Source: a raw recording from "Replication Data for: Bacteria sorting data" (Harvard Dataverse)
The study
Group A Streptococcus bacteria are carried by flow through a deterministic lateral displacement (DLD) device, a microfluidic pillar array that sorts particles by effective size. The deposit holds the videos and images of bacteria inside the device (device 1 in the paper) and in batch.

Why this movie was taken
The deposit has short clips of passages along pillar rows, and others of two outlets and an outlet reservoir. This one is outlet 1, recorded while bacteria were being re-sorted; what re-sorting involved is not explained. The species is non-motile, so movement is passive; whether the bacteria were alive is not recorded. Single view, unlabelled, transmitted light (brightfield inferred), 40X by file name. The static background is subtracted: mid-grey is no change, and objects look dark, bright or ringed depending on focus. They cannot be told from debris with certainty. Whole recording, 0.0 to 20.5 s, 513 frames 40 ms apart; recorded at 150 frames/s, each frame averaging 3 consecutive frames of every 6. Flicker and banding removed, lightly smoothed, fixed contrast. Strain, flow rate and scale unknown; no stimulus recorded.

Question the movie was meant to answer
Not stated; presumably, what objects arrive at outlet 1, with what apparent size and shape, and how do they move?

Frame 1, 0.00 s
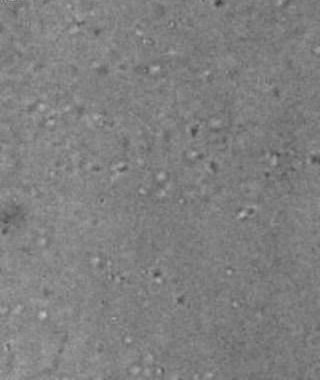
Group A Streptococcus is a non-motile coccus, roughly a micrometre across, that divides in successive parallel planes, as other streptococci do (PMC5393624). When daughters stay joined through their shared wall, they form pairs and then chains, so a chain's length reflects how completely its cells have separated. A DLD pillar array can exploit that: from other work, particles above a critical effective size are bumped sideways along the pillars, while smaller ones weave through with the flow. A chain is harder to predict, because its effective size depends on how it is oriented and rotates at each pillar. This outlet collects one resulting fraction, though I don't know which size class it should hold. Any travel will report flow, settling or Brownian motion, not swimming.

At the start, the outlet holds a sparse suspension of tiny, well-separated objects, with no unmistakable long chain. A broad, faint shadow at the upstream edge could be a larger body far from focus. Most objects are compact spots, consistent with single cocci or short units; a few are elongated or doubled and could be diplococci or short chains, but a bright-dark pair can also come from one defocused cell. The mix of bright, dark and ringed objects suggests that they lie at several depths. Some may be debris, and one frame cannot yet show whether they are moving.

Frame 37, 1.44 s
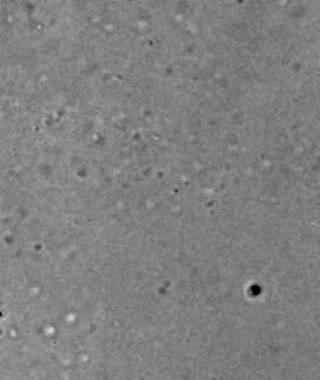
The outlet is carrying its contents passively on a flow that probably slows as it spreads into a wider space. The largest object crosses most of the field in 1.44 s, with successive steps shrinking to about a third of the first, and its path bends away from mid-field as it would in a flow that fans out. A doubled small object, possibly a diplococcus or short chain, starts farther downstream, drifts the same general way more slowly, and itself loses about 40% of its speed before it nears the downstream edge. Slowing against a channel wall could add to this, since the large object also sharpens from a diffuse shadow to a dark core with a halo, so it is moving toward the focal plane by sinking, rising or following a tilted streamline.

That object was the faint shadow at the upstream edge at 0.00 s. It is compact rather than chain-like; a tight clump of cocci, debris or a bubble all remain possible. Behind it, a loose group of small objects enters from upstream, and most arrivals still look like single or short units.

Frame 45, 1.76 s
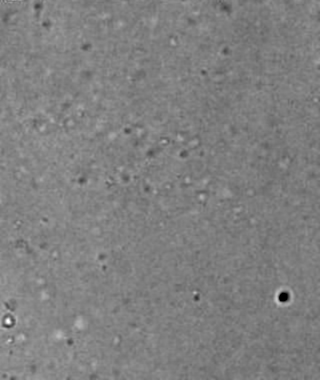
The suspension is moving at different speeds within the same outlet, as expected if pressure-driven flow is slower near walls than at mid-depth. The large object advances steadily here, and a second doubled object, which follows just upstream of it, moves slightly faster. A newly arrived ringed object and the neighbouring bright, blurred objects cover only about a third of that distance. They probably travel closer to a wall, though local streamlines could also differ.

This second doubled object stays together while its axis turns, and one lobe changes from dark to bright. This suggests a linked pair tumbling by shear or Brownian rotation, perhaps a diplococcus, although two nearby cells or defocus remain possible. The large object's outline becomes smoothly round, which favours a bead, droplet or bubble over a clump of cocci.

The small-object group drifts downstream as separate units, some reversing contrast as their depth changes. No long chain is evident.

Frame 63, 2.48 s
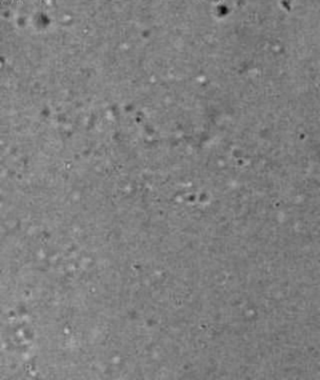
The outlet keeps carrying its contents through in layers of different speed. The large round object holds a nearly steady pace and leaves downstream by about 2.3 s, still round and haloed, so it never shows the lobes expected of a coccus clump. Near one side, another compact object darkens and sharpens while its steps shrink by about a third. That repeats the first object's behaviour, and suggests particles changing depth as they enter slower fluid, or a flow that spreads locally.

The slow ringed object slows further and blurs into several bright and dark spots, which fits near-wall travel and may mean a loose cluster. The doubled object appears to become one blurred bright spot, weakening my tumbling-diplococcus reading.

Mid-field, one dark blur resolves into two neighbouring dark spots that move on together, possibly a pair or short chain turning broadside, though overlapping cells would look similar. A second elongated object beside the sharpening one is another chain candidate. Small units keep arriving, mostly separate.

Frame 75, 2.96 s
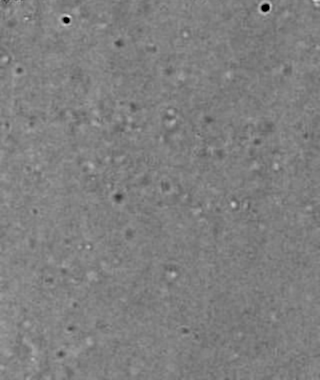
The outlet still carries objects in layers of different speed, and near one side two compact objects now slow while coming into focus. The downstream one loses about 30% of its step size and the upstream one about half, and each becomes a round dark core with a halo. The upstream object is already the slower, which spreading flow alone would not predict, so drift toward slower fluid near a wall is more likely. A mid-field object sharpens with little slowing, however, so focus does not simply report speed. A single coccus should sink well under a micrometre in this half-second, so tilted streamlines or larger, possibly non-bacterial particles fit better than settling cells.

The two dark spots mid-field travel together with nearly constant spacing while one turns bright. They may be linked units of a short chain, but the clear gap between them also allows separate cells sharing a streamline. Other small units keep changing contrast, and no long chain appears.

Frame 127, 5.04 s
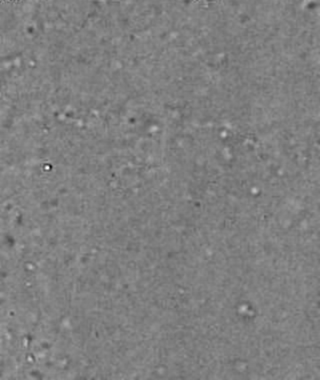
The outlet's flow now appears to carry objects through depth in a shared direction as it slows them. Both compact objects near one side pass from dark cores to bright, ringed or blurred forms, and several mid-field units change from dark to bright downstream. A common order favours tilted streamlines, perhaps turning toward an outlet port, or a focal plane tilted to the channel; random Brownian motion or individual settling would mix the order. Several mid-field units also slow downstream. Their paths fan apart only gently, by about a tenth per second, while a typical unit loses speed about seven times faster, so sideways spreading explains little of the slowing. Fluid that deepens, or carries units into slower layers, is more likely.

Two small dark units farther to the other side close most of their gap over about a second, the rear one catching up until they look like one lobed object. They were separate at first, so apparent doublets here need not be linked cells. A bar-like unit that resolves into two spots and travels together remains a better diplococcus or short-chain candidate.

Small units still arrive unevenly, with no unmistakable long chain.

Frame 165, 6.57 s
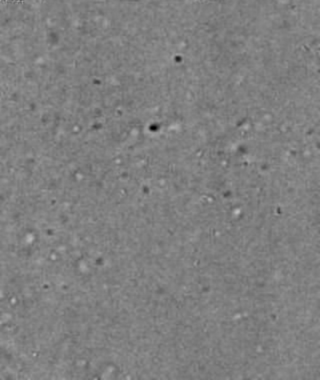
The outlet still slows its contents as it carries them through depth, and it now delivers the best short-chain candidate so far. Two compact objects mid-field travel one behind the other and each loses roughly a third of its speed over about a second. The rear one turns from dark blur to small dark spot to bright spot, and a slower object near the inlet side follows the same dark-to-bright order. This repetition strengthens tilted streamlines or a tilted focal plane over random motion.

Close behind the pair, an elongated dark unit becomes a beaded arc and keeps roughly that curved form as it advances. Several cocci linked in a short, bent chain would look like this, although a loose row of cells sharing a streamline remains possible. Farther upstream, two dark blurs sharpen; the larger becomes a dense, oblong body, perhaps a small clump or debris. Arrivals remain mostly compact units, without an unmistakable long chain.

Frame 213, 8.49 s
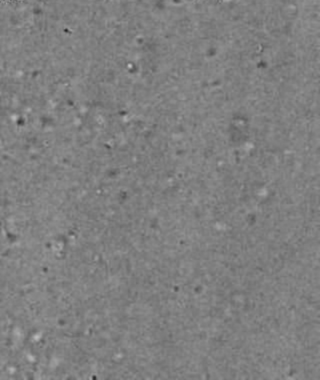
The outlet flow slows its contents as it carries them through focus, and three prominent objects on separate paths now repeat this. The oblong body, a compact object to one side of it and, almost a second later, an arrival to the other side each change from dark to bright at a similar distance downstream, while their steps fall by roughly half within about a second. Sideways spreading explains little of this, since neighbouring paths diverge by only about a tenth per second while a typical unit slows by about 0.7 per second. Streamlines that tilt through depth into slower or deepening fluid would explain the slowing and the crossing together; a tilted focal plane would explain only the crossing.

The oblong body contracts to a small, uneven dark core, then becomes a round bright spot inside a ring before fading. Much of its apparent bulk was therefore probably defocus, and nothing shows separate cocci, so my clump reading weakens. The beaded arc cannot be followed confidently as one unit, which also weakens it as a chain candidate.

New small units keep arriving unevenly, including a loose group near the inlet side, but no clear long chain.

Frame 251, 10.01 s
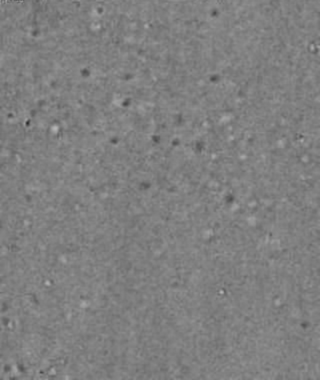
The outlet keeps delivering mostly separate units at an ordinary rate, carried past one another at different speeds. At about 9.0 s a set of dark units occupies mid-field, but these are fast ones that were already a fifth to almost half of the way across at 8.49 s; the loose group near the inlet side has barely advanced. More dark blurs follow in the same lane by 10.01 s. The lane is no fuller at either time than it usually was before, so these groups look like chance spacing between fast and slow units, not surges from the pillar array.

One unit looks two-lobed at 9.01 s, blurs to one spot, then appears elongated and finally finely speckled while losing about half its speed. It seems to stay together for a second, so a diplococcus or tiny clump is possible, but its changing outline also fits passage through focus. Its separate neighbour keeps pace, slows similarly and turns from dark to bright. Farther to one side, two dark units hold a clear gap as they slow and brighten, so they are more likely separate cells sharing a flow path than a chain. These repeats support a flow that slows units as it carries them through depth. No clear long chain appears.

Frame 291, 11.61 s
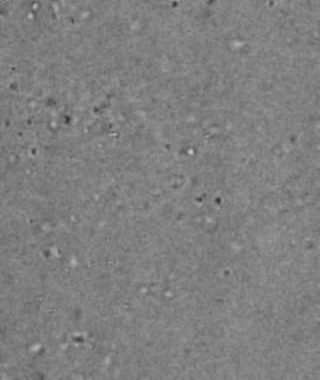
The outlet's flow now separates its contents by how far they travel before crossing focus, so the common crossing distance I gave at 8.49 s does not hold for all objects. A dark unit near one side sharpens by 10.29 s, turns bright by 10.53 s, then fades as its speed falls by about half. Two faster dark units get much farther downstream and are still dark at 10.81 s, although they slow by roughly a quarter to a third. Tilted streamlines carrying particles from different starting depths would explain this better than one focal position for the whole outlet.

Two dark units mid-field keep a clear, nearly constant gap from 11.09 to 11.61 s while sharpening. They could be parts of a chain, but separate cells sharing a streamline fit equally well. A short bar near the inlet side at 11.61 s is another possible diplococcus. Further groups enter along at least two lanes, mostly as compact units, with no clear long chain.

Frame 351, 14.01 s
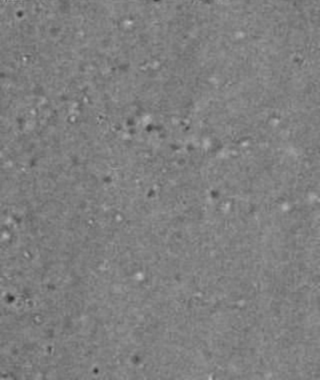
The outlet receives its tightest crowd yet. Around 12.4 s separate units gather in one part of the mid-field lane, with mostly dark forms behind and bright blurs ahead, as the usual dark-to-bright order predicts. The lane as a whole holds no more units than it did between about 4.0 and 4.6 s, so this is local crowding, not clear evidence of a surge in supply. The crowd has loosened by about 13.6 s, and another loose group occupies the lane at 14.01 s.

The two dark units I suggested might be chain parts both turn bright by 12.41 s and lose over a third of their speed, while their gap widens slightly. Another pair, much farther apart and surely unlinked, also keeps its gap while brightening. Constant spacing is therefore weak evidence for a chain.

Ahead of the crowd, an elongated dark body at 12.41 s appears to resolve into several spots in a row by 12.81 s. A ringed front unit then draws slightly ahead of a blurred companion. Overlapping cells or a loose cluster fit better than a stiff chain, though defocus hides any links.

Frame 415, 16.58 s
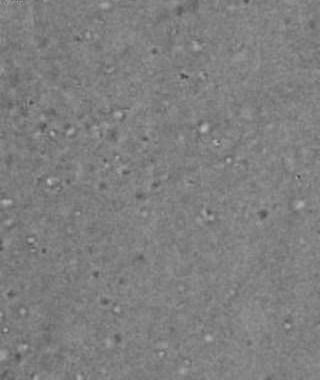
The outlet now delivers what are probably small clumps among its mostly separate units. Two dense, uneven bodies follow almost the same mid-field path about 1.3 s apart. The first is lobed and dark at 14.85 s, probably becomes a speckled form and then an elongated bright body, and fades towards a single bright spot by 16.58 s, losing roughly two-fifths of its speed. The second sharpens from a dark blur at 15.74 s into a compact lobed body at 16.14 s, then shows several bright spots around a dark centre as it slows by about a third. Tightly joined cocci would look like this, but so would debris or overlapping cells, and the changing outline again tracks focus. Neither shows a linear chain.

Nearby, a dark unit remains dark farther downstream than many brightened ones, which still favours several starting depths. The lane is crowded until about 14.85 s, sparser by 15.29 to 15.74 s, then refills, a swing no larger than units arriving independently would give.

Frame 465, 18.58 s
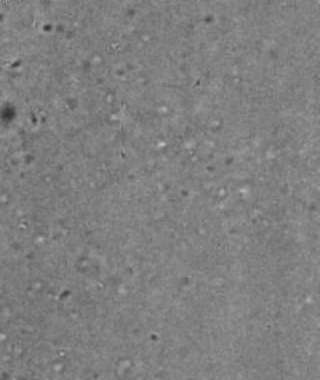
The outlet passes one more crowded burst, then begins receiving larger-looking bodies. Dark units pack the mid-field lane at 16.90 s, become smaller and brighter as they advance, and have largely dispersed by 18.26 s.

Two particles show how depth probably sets both speed and contrast. The unit I noted as still dark leaves dark by about 17.26 s at nearly steady pace. Another, nearer one side, goes from dark blur to haloed core to bright ring, then fades, losing more than half its speed by 18.58 s. At similar distances downstream it is clearly slower than the first, which fits a path closer to a wall, though local streamlines also differ. Its brief doubled look at 17.58 s gives way to one ringed spot, so it is weak evidence for a diplococcus.

At 18.58 s a broad shadow appears at the inlet side, resembling the first large object's arrival; a clump, bead or bubble is possible. Nearby elongated and paired dark units are short-chain candidates, but unresolved.

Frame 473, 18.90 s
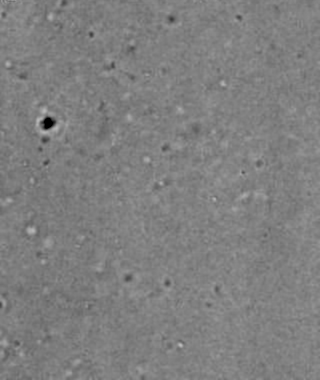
The outlet slows the large body as it carries it into focus, so its arrival matches the first large object's. The shadow at the inlet side becomes a dense dark core with a halo by 18.90 s, while its speed falls by more than half. Its outline stays angular rather than smoothing to a circle, which favours a compact clump or irregular debris over a bead or bubble.

Several small units lie close to it, but they do not appear attached. The large body gains on the paired units ahead of it, which then merge with its edge or are lost in its halo, and it draws level with three slower units on one side. That makes them look like a tail, probably only because objects at different depths overlap in projection; some of the angular outline could have the same origin.

Farther to that side, an elongated chain candidate shrinks to a fine mark and fades without resolving into cocci. Faster units nearby stay dark, again consistent with different depths.

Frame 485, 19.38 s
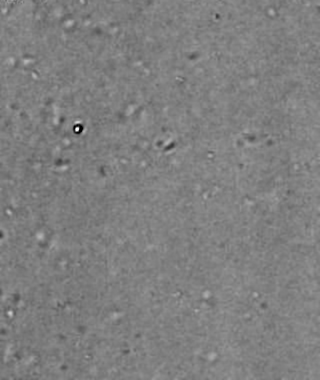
The outlet carries the large body through focus in the same dark-to-bright order as the small units, and its slowing has nearly levelled off. Its angular outline becomes a smooth oval by 18.98 s, shrinks, briefly looks notched at 19.30 s, and is a dark ring with a bright centre by 19.38 s. This weakens my angular-clump reading at 18.90 s: a refractile bead or droplet, or a dense clump, would all fit. The small units beside it turn bright and fall behind, so the apparent tail was probably an overlap of separate objects.

Ahead, a blur moving nearly twice as fast sharpens into an oblique bar with a smaller companion. The bar keeps its tilt for the last few steps, making it a short-chain candidate, though no individual cocci resolve. Farther downstream, another dark blur opens into a loose row of spots that travel together, so it is probably a loose cluster or overlapping cells rather than one large body.

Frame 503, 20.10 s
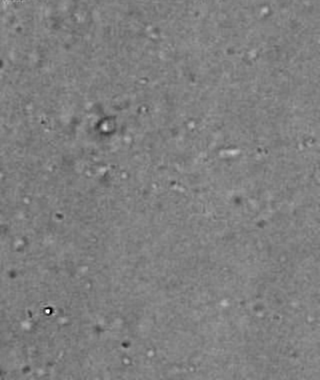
The outlet now carries a second large object through focus while the first slows again, so my "nearly levelled off" was premature. The first body holds its pace until about 19.86 s, then its steps shrink by roughly half as its sharp ring blurs into an uneven halo with an off-centre bright spot. A sphere should defocus more evenly, so this shifts the balance back toward a dense clump or irregular debris, though overlap with nearby units could add to the unevenness. The second, near the other side, goes from dark core to bright centre, losing almost half its speed, and stays round. It could be a bead, a droplet or a compact clump.

The oblique bar and its companion thin to a fine row by 19.62 s, then become one bright, elongated body along the flow. Staying elongated through focus makes this one of the better short-chain candidates, perhaps aligned by shear, although end-to-end neighbours could look the same. The row farther downstream stays separate spots, favouring a loose cluster.

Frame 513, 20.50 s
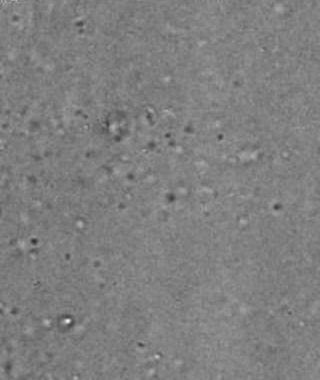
The outlet flow still fans out gently as it carries a crowd of units through, as it has throughout. The second large object, near one side, drifts obliquely away from mid-field as it advances; a small unit beside it does the same, while a bright unit on the opposite side veers slightly the other way. The fan widens by only about a tenth per second while a typical unit slows by about two-thirds per second, so most of the slowing probably comes from movement through depth into slower or deepening fluid. Separate dark units now fill the mid-field lane more than at any earlier time, and several overtake the first large body, probably at another depth, as it creeps forward and fades into a broad, mottled patch.

The second object also gains an off-centre bright spot within its widening ring. Unevenness therefore cannot favour a clump as I argued at 20.10 s, because uneven illumination could give the same look; both large objects remain unidentified. The bar breaks into a patchy blur, which weakens it as a chain candidate without excluding one.

Outlet 1 thus ends receiving mostly compact, separate units, with a few larger bodies and no confirmed chain.

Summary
Non-motile group A streptococci, mixed with possible debris, pass through outlet 1 on the flow; nothing shown requires swimming. Mostly compact, separate units arrive throughout. Crowds form and disperse, the tightest near 12.4 s and the fullest at the end, but arrivals vary no more than independent units would, so there is no sign of pulsed supply. Most followed objects slow downstream, typically by a third to a half within about a second. Paths fan apart from the start, but by only about a tenth per second, about one-seventh of the typical rate of slowing, so most of the slowing probably comes from fluid that deepens or carries units into slower layers. Objects that change contrast almost always go from dark to bright, which settling or Brownian motion alone would not easily produce. Faster units travel farther before they cross focus, which suggests several starting depths. A few larger bodies also pass: one round object leaves by 2.3 s, and others arrive from 18.6 s and during the last second or so. None could be identified, and several apparent chains blurred or broke into spots.

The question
The movie answers this partly. It answers motion best: objects are carried passively, slow as they travel and move at depth-dependent speeds, as the sequences at 8.5, 11.6 and 19–20.5 s show. Arrivals look mostly compact and separate (0.00, 10.01 and 20.50 s), with some doubled or elongated units and a few larger bodies (2.96 and 18.58 s). True size and shape remain unclear, because focus changes outlines and separate cells overlap, as at 5.0 s. The companion recording of outlet 2 helps: its objects cover about twice the image area at the median, large ones are about twelve times as frequent, and many lie in loose rows or clumps. Outlet 1 therefore probably carries the smaller, more separate fraction, although focus may differ between the recordings. Without a scale or the inlet population, neither shows how well sorting worked.

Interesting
First, no long chain was confirmed here, and neighbours lie only slightly closer together than chance would put them (at most about 1.1 times the chance number of close pairs, against up to 1.7 at outlet 2). Sorting may have sent chains and clumps to outlet 2, or the two outlets may have received differently handled samples. I am fairly sure that obvious long chains are rare here, and favour sorting as the reason. Stop-flow z-stacks with a cell-wall stain could compare chain lengths at the inlet and both outlets.

Second, slowing and the passage through focus go together, which suggests streamlines that climb or sink toward a port or into a deeper chamber. A tilted focal plane would give the contrast order but not the slowing. I am confident of the pattern, but the geometry is a guess. Tracking inert beads at several known focal heights would map the flow.

Third, the large bodies could be clumps of cocci held by surface adhesins or matrix, or beads, droplets or debris. Their identity is wide open. Staining with group A carbohydrate antibody and a DNA dye would test this, and viability dyes would show whether the cells are alive.

